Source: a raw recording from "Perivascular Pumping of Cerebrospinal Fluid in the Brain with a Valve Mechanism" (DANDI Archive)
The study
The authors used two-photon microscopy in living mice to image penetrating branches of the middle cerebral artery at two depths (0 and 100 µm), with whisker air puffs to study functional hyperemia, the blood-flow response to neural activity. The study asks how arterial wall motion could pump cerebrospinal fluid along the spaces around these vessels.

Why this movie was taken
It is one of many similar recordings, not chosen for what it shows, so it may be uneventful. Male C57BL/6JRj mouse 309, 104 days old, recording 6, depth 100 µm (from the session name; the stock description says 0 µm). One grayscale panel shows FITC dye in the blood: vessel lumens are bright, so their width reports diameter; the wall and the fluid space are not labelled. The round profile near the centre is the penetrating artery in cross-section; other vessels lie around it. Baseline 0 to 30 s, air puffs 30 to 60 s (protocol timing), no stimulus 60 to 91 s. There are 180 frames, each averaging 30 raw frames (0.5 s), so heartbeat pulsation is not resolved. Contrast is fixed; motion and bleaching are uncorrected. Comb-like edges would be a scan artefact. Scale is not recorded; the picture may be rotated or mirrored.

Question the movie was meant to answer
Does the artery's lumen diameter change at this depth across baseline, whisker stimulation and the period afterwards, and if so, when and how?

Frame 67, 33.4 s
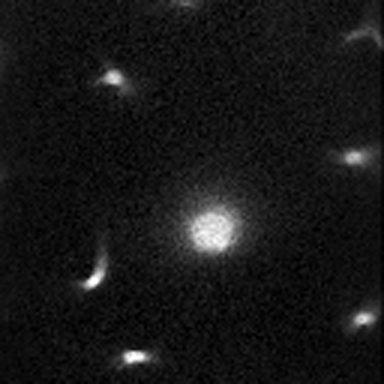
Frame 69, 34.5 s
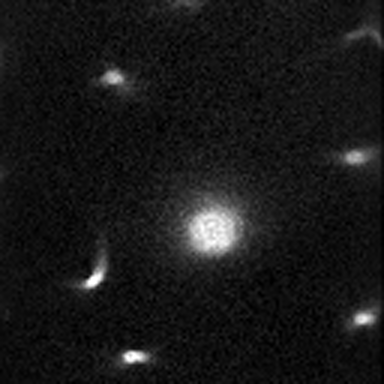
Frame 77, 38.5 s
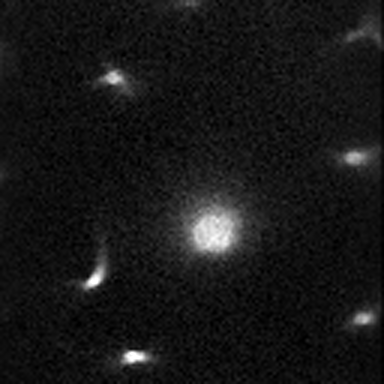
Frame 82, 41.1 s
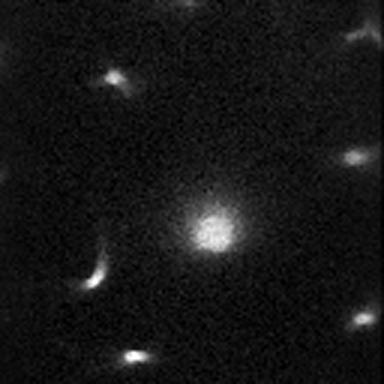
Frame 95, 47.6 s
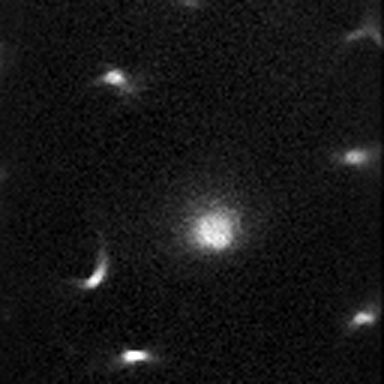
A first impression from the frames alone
Two full-size dilations about 17 s apart during nominally steady puffs, with complete re-tightening between them. Seen: the lumen widens from about 32.4 s to a peak at 35.5 s (about 24% above its size just before), tightens past its pre-puff width by 43-44 s, then opens again from 50.2 to 52.7 s by about 27%. The edge moves on all sides while the neighbouring capillaries stay in place. Known from notes: a late, partly astrocyte-dependent phase of smooth-muscle calcium decrease is reported at 20-30 s of puffs, but there the artery stayed wide between phases (PMC9780254). Inference: a two-phase coupling response, adapting then renewed neural drive, or two behavioural bouts. The full return to tone between peaks is the unexplained part.

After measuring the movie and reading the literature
Brain artery opens twice during whisker stimulation
While a mouse's whiskers were puffed for 30 seconds, a small artery diving into its brain opened, closed fully and opened again; two openings appeared in all six recordings checked (four mice), the first always on time, the second at variable times, and with full closing between them in four.

The penetrating artery in this movie opens twice during the 30 s puff period, and the observation is sound. It starts to widen 2.6 s after the nominal puff onset and peaks at 35.5 s, 23% above its pre-puff diameter. It is back to that diameter by 43-44 s, drifts to 8% below it by 49 s, then re-opens to a peak at 52.7 s, 29% above the trough. An edge measure that ignores brightness gives the same peak times, and all four quadrants widen. Neighbouring capillaries and picture position stay steady. Some of the undershoot is slow narrowing through the whole movie. Half-second frame averaging cannot make events this wide.

What causes the second opening is untested: there are no sham recordings, puff logs, behaviour or cell signals. All six movies (four mice) show two peaks, though in mouse 312 they nearly merge. The first is tightly timed, starting at 2.75 ± 0.29 s. The second is not: 16.4 ± 4.2 s, range 9.4-20.5 s, and the contrast holds when each mouse counts once. Near-complete re-tightening occurs in four of six movies, from two mice.

Some second peaks could be spontaneous vasomotion. Mouse 309 oscillates near 0.06 Hz, and even this movie has a 12-14% rise at 23 s without puffs. The second rise is 1.7 to 5 times the largest no-puff rise in four of six movies (three mice), only marginally larger in mouse 312, and no larger in 309 at the surface. So a second dilation is often linked to the stimulus period, without being time-locked.

My reading, about 55% likely, is a fast neurovascular response that adapts, then re-excitation of a slow arteriolar feedback loop: vasomotion, myogenic rebound or an astrocyte-triggered dilation. This is inference. A behavioural bout is the main rival: surround movement before the second onset is high in one movie and raised in another, but ordinary or low in four, including this one. Uneven puff delivery is also possible.

It is not new in kind. In awake mice given 30 s of puffs, arterioles respond in two phases, with smooth-muscle calcium falling at about 2.5 s and again at 20-30 s, though mean dilation grows (PMC9780254). A later model proposes renewed dilations two to three times in 30 s (PMC13138759). What is left is the near-full return to tone and the scattered second latency. Averaging our six traces leaves only a low hump, so trial averages could hide both. The source paper could not be read. Many repeats per artery with logged puffs, whisker and pupil video, and sham periods would decide.

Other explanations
1. Behavioural or arousal bout (whisking, startle, running), about 20%. For: variable latency; surround frame-difference just before the second onset is at the 99th percentile in 309 r8 and the 88th in 314. Against: 50th (this movie), 11th, 14th and 31st percentiles in the other four. In this movie surround motion was higher before the first onset (93rd percentile). Frame averaging makes this a weak detector, so the rival stays open.
2. Chance spontaneous vasomotion, about 15% overall, and the likely account of the 309 r1 second peak. For: mouse 309 oscillates without puffs; no excess in 309 r1, marginal excess in 312. Against: clear excess in 4 of 6 movies (3 mice).
3. Uneven puff delivery (a gap or second train), about 10%. Puff times are protocol values, not recorded. Against: a fixed programme would not spread second onsets from 39.4 to 50.5 s while holding the first within 0.7 s. Manual or failing delivery remains possible.
4. Focus, motion, bleaching or threshold artefact, under 2%. Brightness-independent edge, steady capillaries and drift of no more than 2 px.
5. The published late phase (PMC9780254). It overlaps the best explanation in timing, but its mean dilation keeps growing over 30 s, whereas the lumen returned to pre-puff size in 4 of 6 movies here.

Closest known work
Nearest: PMC13138759 (opened), a model of arteriolar dynamics. It proposes that delayed myogenic constriction after the first dilation triggers an astrocytic dilation, and that this cycle may occur two to three times in a 30 s stimulus, pointing to stepwise behaviour in the PMC9780254 data. It also derives about 0.1 Hz vasomotion from delayed myogenic feedback. Left as new: measured near-full re-tightening between dilations and the scatter of the second latency, neither of which the passages read report.
PMC9780254 (opened): awake mice, 30 s whisker puffs, penetrating arterioles. Same: two components, the first within 5 s; smooth-muscle calcium falls at about 2.5 s and again at 20-30 s; late part depends on astrocyte calcium and NMDA receptors. It cites earlier awake work with bimodal responses (refs 15-17, not opened). Different: mean dilation escalates; a quick return to baseline is described only under AP5.
PMC11023696 (opened): vasomotion entrained by a 0.25 Hz visual stimulus; sensory drive can alter ongoing vasomotion. Different stimulus, timescale and vessels.
PMC12692548 (opened): review of noradrenergic slow vasomotion over tens of seconds, mainly sleep; no puff response in the passages read.
PMC7441569 (opened, a check, no passage matched), PMC10336390 (opened, a check, only references matched), PMC12567072 (opened): modelling; no repeated-dilation trace found.

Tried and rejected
Focus or z-shift: rejected, capillary brightness does not follow diameter. Changing dye brightness: rejected with a steepest-edge radius. Lateral motion: no more than 2 px slow drift. Duplicated frames and saturation: none that matter. Movement before the second onset: not consistent, weak detector; the shift estimate for 310 r1 stayed near zero and was not relied on. Fixed second latency: not supported.
Own error corrected: the 38-60 s rises in checks used a trailing 6 s minimum that could reach back into the first dilation, which inflated 312 r2 (10.0%). A check restarts at the trough and gives 5.2%, so the earlier wording that all three quiet mice clearly exceed baseline was withdrawn.
Peak counting is not specific in mouse 309: with the edge measure 309 r8 has 5 small peaks in 8-30 s without puffs, so rise size, not peak count, was compared. One remembered paper id opened an unrelated article.

